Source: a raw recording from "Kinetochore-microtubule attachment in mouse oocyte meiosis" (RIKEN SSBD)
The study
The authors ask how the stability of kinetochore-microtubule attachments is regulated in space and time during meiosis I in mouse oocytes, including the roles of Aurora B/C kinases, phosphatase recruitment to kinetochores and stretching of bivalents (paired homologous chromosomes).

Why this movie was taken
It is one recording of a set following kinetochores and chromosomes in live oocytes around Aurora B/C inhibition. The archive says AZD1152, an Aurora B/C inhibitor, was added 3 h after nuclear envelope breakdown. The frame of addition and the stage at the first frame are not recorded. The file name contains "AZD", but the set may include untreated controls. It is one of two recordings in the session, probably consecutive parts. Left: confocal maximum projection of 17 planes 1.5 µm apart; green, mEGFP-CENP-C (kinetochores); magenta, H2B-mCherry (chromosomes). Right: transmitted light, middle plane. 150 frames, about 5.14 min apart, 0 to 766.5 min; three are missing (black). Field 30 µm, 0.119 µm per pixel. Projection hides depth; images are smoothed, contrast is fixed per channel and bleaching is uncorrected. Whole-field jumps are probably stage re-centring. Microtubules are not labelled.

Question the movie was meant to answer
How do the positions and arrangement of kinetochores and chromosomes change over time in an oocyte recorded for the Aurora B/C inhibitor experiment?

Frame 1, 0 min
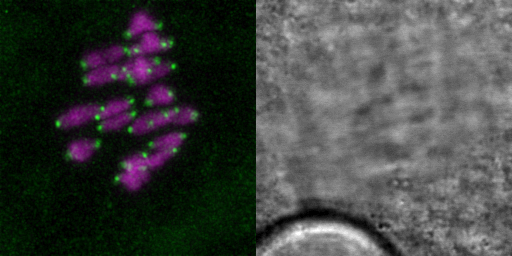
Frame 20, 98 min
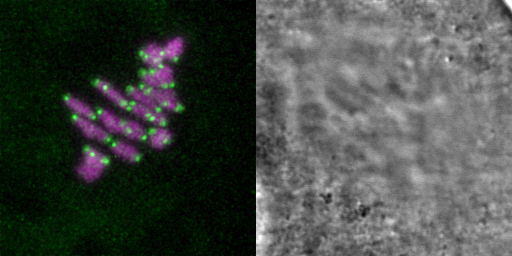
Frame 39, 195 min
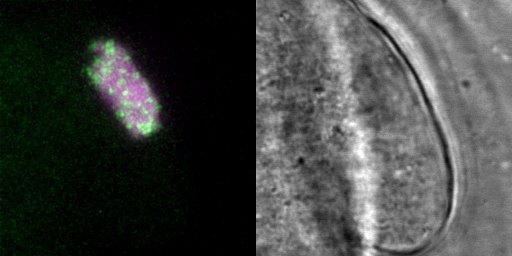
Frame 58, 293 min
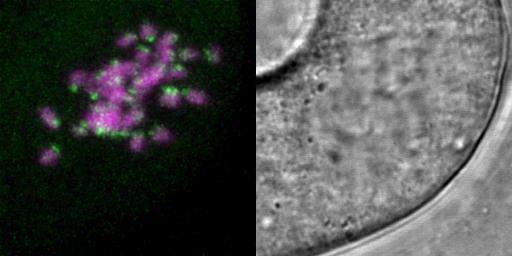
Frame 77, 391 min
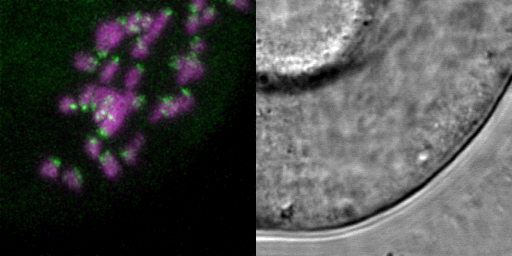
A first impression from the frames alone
Anaphase reverses: both chromatin ends recoil together within about 5 min. Seen: chromatin spans about 23 µm at 165 min and 20 µm at 175 min, then about 13.5 µm at 180 min with no second mass left behind, while CENP-C stays spread to both ends. Loss of about 6.5 µm in one interval is faster than the later single-chromosome movements (0.5-0.9 µm/min). Inference: the separated sets may still be joined by stretched chromatin or uncut cohesion and spring back when the midzone or pole pulling fails. Regression of the lobe could instead push them together, and tilt in depth could exaggerate the shortening. Partition loss (by 211 min) follows the recoil, so recoil may not be merely a result of furrow regression.

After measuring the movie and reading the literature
Separating egg chromosomes come back together
In one filmed mouse egg precursor, two half-sets of chromosomes began to pull apart but never fully parted, appeared as one short clump while the small daughter-cell bulge was still there, and most likely all stayed in the egg after that bulge was taken back.

What could not be tested comes first. There is no microtubule label, no cohesin label, no depth information, and no record of which oocytes had drug. Cause is therefore inference.

In this oocyte anaphase of meiosis I begins at about 155 min. Chromosomes stretch between two denser ends with chromatin and kinetochores all along, so the sets never fully part. From 165 min the longest dimension falls from 23.0 to 22.1, 19.2, 13.5 and 12.4 µm in successive frames, and the kinetochore span falls with it. The shortening in the image is robust to threshold. It takes two to three intervals, its largest step is 5.0-5.9 µm, and per end it is about 0.55 µm/min, not faster than the single-chromosome movements it was contrasted with.

The images are projections, and the axis turns in the plane as the mass shortens. Tilt could produce part of the sharpest step. It is unlikely to explain all, because the mass stays short while turning and later becomes nearly round.

Did one set leave the view? In L3, which divides, re-centring on the polar body gives a similar compact mass. Here 64-81 spots are resolved at frames 58-61, against 22-41 for one set in L3, so both sets are almost surely in the cell by then. At the time of shortening, however, only 34-43 are resolved, as for one set. Total H2B does not fall as it does early in L3, but it proved unreliable, since one set in L3 later recovers most of the starting signal. That both sets lie in the short mass is inferred, mainly because chromatin was continuous one frame earlier and nothing enters across the field border.

The lobe border remains visible for about 25 min after the main shortening. The reader's order holds in this oocyte, though order is not cause and the lobe does change shape at frame 36.

Uncut cohesion is not shown. Many later chromosomes are small bodies with kinetochores at one end, so many homologs had separated by then. Bridges at 170 min are not excluded.

L12 also fails to divide and retracts its lobe, but its sets fold and stay linked without forming a short bar. Failed division is 2 of 2 such oocytes; compact recoil is 1 of 2.

The outcome is known: Aurora B/C-deficient oocytes extrude and retract a polar body, contain univalents and become polyploid, and AZD1152 is said to look alike (PMC3937256). Spindle collapse followed by recession of the protrusion is reported after Cdk1 inhibition (PMC6168559). Only the fine timing, in one oocyte, was not found in print. The source paper could not be read.

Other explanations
1. Elastic recoil through stretched chromatin or uncut arm cohesion: about 20%. For: continuous chromatin in frame 35; strands between sets in L12. Against: by frames 53-61 many isolated chromosomes are small, with CENP-C at one end, so many homologs had separated by then; ordinary speed per end; no recoil in L12. Resolution before frame 36 is not shown.
2. Lobe or furrow pushing the ends together: about 20%. For: lobe changes shape between frames 35 and 36. Against: lobe persists for several frames after shortening.
3. Tilt in depth as main cause: about 15%, likely a contributor. A 45-degree tilt with 13-14 µm depth fits the 24 µm stack. Against: length stays 12.4-13.1 µm while the axis turns, and the mass later is 9.8 x 8.0 µm. Brightening (0.304 to 0.426) is weak evidence, since depth also alters it.
4. Only one set in view in frames 36-51, the other out of the stack or field after re-centring and returning by frame 58: about 10%. For: spot count 34-43 equals one set; L3 shows just such a re-centring; H2B and spots rise over frames 51-58. Against: chromatin is continuous one frame earlier, H2B does not drop as in L3 at the comparable time, nothing enters across the field border, and the frame-51 clump appears to disperse outward. Entry from depth was not tested.

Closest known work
Nearest opened: PMC3937256 (passages). Oocytes expressing dominant-negative AURKC begin polar body extrusion, fail cytokinesis and retract the polar body, all containing univalents, 100% polyploid; stated to resemble ZM447439 and AZD1152 treatment. Same outcome and class of perturbation. Differs: 20 min sampling, no kinetochore marker, no timing of chromatin shortening against lobe loss in the passages read; its movies and figures were not viewed.
PMC4534787 (opened, passages): review with the same outcome, including AZD1152.
Yang 2010, PMC2903667: cited by those papers as the original; not in the open collection.
PMC6168559 (opened, passages): spindle collapse after protrusion begins is followed by the protrusion receding, 4 of 4 flavopiridol-treated mouse oocytes. Same proposed order; different cause (Cdk1 inhibition).
PMC8218814, PMC7405647 (abstracts only): elastic tethers and backward anaphase movement in crane-fly spermatocytes. Different cell and cause.
PMC3878103 (opened, passages): MKlp2 inhibition blocks polar body extrusion; recoil does not appear in the passages read.
Left as new: only the 5 min timing, in one oocyte, of shortening before lobe loss.

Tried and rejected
H2B total as proof that both sets remain: withdrawn, because a single set in L3 regains 2021 of 2281 by frame 50. Late spot count (64-81 against at most 41) kept. Threshold artefact: rejected at five thresholds. Missing or repeated frames at 33-43: none seen. Registering frames by transmitted light: failed, weak and inconsistent peaks. Looking for a second mass entering in depth over frames 51-58, and following each end: not done.

